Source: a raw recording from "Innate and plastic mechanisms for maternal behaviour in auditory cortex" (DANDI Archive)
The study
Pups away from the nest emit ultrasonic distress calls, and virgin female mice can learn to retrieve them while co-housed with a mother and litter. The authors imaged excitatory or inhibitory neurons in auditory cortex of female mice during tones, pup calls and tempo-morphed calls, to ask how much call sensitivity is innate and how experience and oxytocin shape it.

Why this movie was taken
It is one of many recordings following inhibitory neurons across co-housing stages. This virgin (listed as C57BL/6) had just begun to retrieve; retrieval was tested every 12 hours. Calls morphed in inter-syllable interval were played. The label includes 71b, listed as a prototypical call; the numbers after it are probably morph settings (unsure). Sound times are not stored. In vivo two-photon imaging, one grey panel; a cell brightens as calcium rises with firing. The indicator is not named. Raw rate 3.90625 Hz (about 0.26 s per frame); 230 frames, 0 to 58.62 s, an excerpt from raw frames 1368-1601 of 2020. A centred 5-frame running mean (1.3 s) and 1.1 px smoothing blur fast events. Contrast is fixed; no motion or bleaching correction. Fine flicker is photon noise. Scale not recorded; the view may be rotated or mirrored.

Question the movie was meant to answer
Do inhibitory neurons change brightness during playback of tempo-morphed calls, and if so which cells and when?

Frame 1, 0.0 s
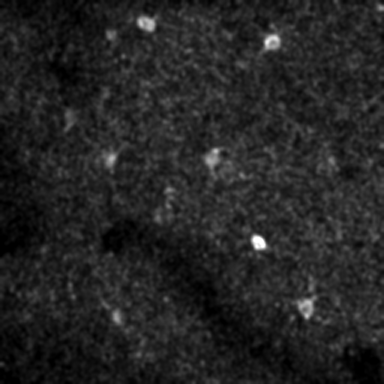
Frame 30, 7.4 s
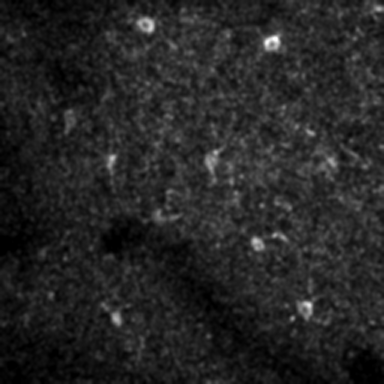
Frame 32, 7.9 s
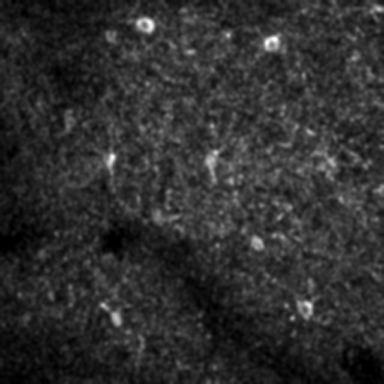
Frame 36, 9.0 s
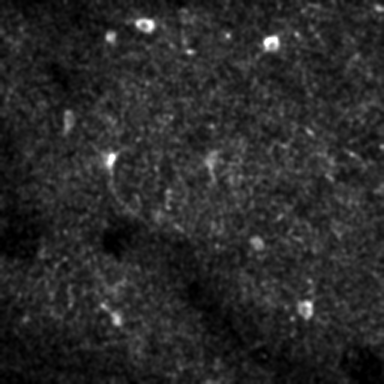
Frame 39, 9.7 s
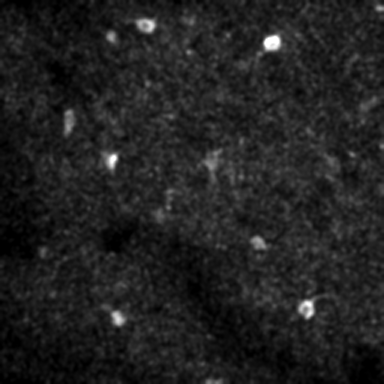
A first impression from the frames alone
A pair of interneurons may answer after the network volley rather than with it. Seen: the small round cell peaks near 10.8, 22.4, 30.5 and 41.7 s. These peaks come about 1.6 to 3.2 s after the mesh peaks at 8.2, 19.2, 28.9 and 39.2 s. It is not raised during the first volley (8.2-9.0 s). On a 40-frame count these rises fall at positions 0-8, while the volleys fall at 33-36. The unexplained high level at 0-1.3 s (frames 1-6) has the same position, as if it trailed a volley just before the excerpt. The near-side partner joins near 1, 11, 22.4 and 42 s. The summary called this cell untied to the cycle because it looked for rises during the volley. Inference: it could be an offset, rebound or disinhibited response, or firing driven by movement after a sound. Against this, events at 37.6 and 46.2 s are off phase, the fifth volley has no follower, and the tissue slips near 10.5 and 30.2 s.

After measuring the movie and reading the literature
One interneuron tracks brain slip, not calls
A small inhibitory nerve cell that seemed to answer just after each presumed sound response mostly brightens when the brain image slips sideways (9 of 12 rises), and in another session the same cell shows no sound-following pattern; whether the mouse's movement causes this is untested.

The decisive tests, behaviour, sound times and all 2020 raw frames, cannot be run. What follows separates what is seen from cause.

The question was whether two inhibitory neurons answer just after the network response to pup calls. The mesh brightens five times, at frames 33, 76, 114, 154 and 197. Its best phase on a 40-frame raw cycle starts at 1-4 in five of six movies, three mice, so I infer sounds near raw frames 40k. The amplitude is small in two movies and the sixth disagrees. A sound just before the excerpt is plausible but unseen.

The reported small-cell rises exist, but only 4 of its 12 rises fall in the post-sound window, against 2.1 expected, and 9 of 12 fall near a sideways slip of the tissue, against 4.4 expected. Locking is not significant by circular shift (p = 0.17 and 0.07). Some measurements favour the first reader: the fold ranks third of 40, or first without frames 1-15, and the near partner's window is significant from frame 16. That last result vanishes from frame 48 (p = 0.54), so it rests on the large event at frame 43. The pair correlation falls from 0.44 to 0.14 without that event and the opening.

With equal regressors, slip explains 14, 23 and 33% of the small cell from frames 1, 16 and 48; the window explains 10, 7 and 0.3%. The same cells recur in rec_15980911. There neither follows the sound cycle (rank 28 of 40), and the small cell rises at 5 of 7 slips (p = 0.013; six neighbours p >= 0.165). Against specificity, several other cells correlate with vertical displacement here, and one neighbour with lateral displacement there. Rises at 5, 88 and 162 have no slip.

Could processing have made it? The five-frame mean widens both events and slips by about a second, so it can create apparent coincidence and hides order; the short excerpt gives only five trials, and choosing it cannot be corrected for. Saturation clips the largest peaks. Sideways shift alone predicts at most 2% here and 15% there, far below the measured changes, but a depth shift of this cell is not excluded.

I favour movement- or arousal-linked firing of one cell (65%), untested. Movement-linked subsets are known in auditory cortex (PMC13326863), as are arousal-linked VIP cells (PMC9683790) and offset firing (PMC9525174). The source paper was not readable. The offset reading is not supported and the likely explanation is ordinary.

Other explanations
1. Focus or shift artefact as main cause, about 20%. For: slips coincide in time; in rec_15980911 sustained position goes with sustained brightness. Against: in-plane simulation gives only -2.0 to +0.6% here and -14.9 to +4.2% in rec_15980911, against measured -41 to +42%; pattern correlation with the mean is little changed at slips (0.90-0.93, median 0.92; 0.83-0.86, median 0.85). It is weakly related to the cell (r = -0.19 and -0.08). A depth shift of this one compact cell is not excluded.
2. Offset, rebound or disinhibited response, about 8%. For: rank 3 of 40 (rank 1 without frames 1-15); the two named cells were the only 2 of 20 ROIs ranked <= 3; the opening level fits a presumed sound nine frames before frame 1; the near partner's window is significant from frame 16 (four lags, p reported 0.0). Against: the near result rests on frame 43 (p = 0.54 from frame 48); 4 of 12 small rises in window; none after volley five; 0 of 2 cells in rec_15980911.
3. Sound-triggered twitch driving the cell, about 7%. For: slips 42 and 119 come 8-11 frames after presumed onset. Against: 2 of 5 trials, and 2-3 s late, while published sound-triggered whisking starts at 67-100 ms.
4. Chance alignment of spontaneous firing probably supplies 5, 88 and 162 and overlaps with the lead explanation.

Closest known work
Nearest opened: PMC13326863 (passages). Brief whisking with whole-body twitches is represented by a subset of mouse auditory cortex neurons, differently when spontaneous or sound-triggered. Same: brief movement-linked activity in a subset of cells. Differs: movement filmed there; here inferred from image slip, in inhibitory neurons of a co-housed virgin. What is left as new: only one cell keeping the slip link in two sessions, which is a small extension at most.
PMC9683790 (passages): VIP cells follow arousal and running in several areas; the running effect was not significant in auditory cortex photometry. Here cell type is unknown.
PMC9525174 (passages): offset firing common in narrow-spiking and PV cells, less in SST; electrophysiology, noise bursts.
PMC6751373 (passages): movement reduces auditory cortex responses.
PMC8387235 (passages): same field of study, photometry of auditory cortex in co-housed virgins.
PMC8058405 and PMC10499203: abstracts only, not opened.

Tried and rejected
- Post-volley locking by circular shift and 40-phase fold: not robust.
- My earlier regression gave motion four regressors and the window one; repeated with equal numbers. The small-cell window stays non-significant (four lags p = 0.121, 0.251, 0.943), the displacement p is 0.049, 0.0, 0.0.
- In-plane shift simulated in both movies: too small.
- Opposite-direction slips: rises are mixed (six of eleven positive by more than 20%, others to -94%), so the link is to one direction.
- Automatic screen for post-phase cells: main 2 of 20, rec_15980911 0 of 28, others 3 of 20, 0 of 18, 2 of 21, 0 of 24; 7.5% expected by chance.
- Small-cell pixels saturate at frames 1-8, 41-44, 120-121, 180-184, so peaks are underestimated.
- Not possible: all 2020 raw frames, behaviour, sound times, a structural channel.

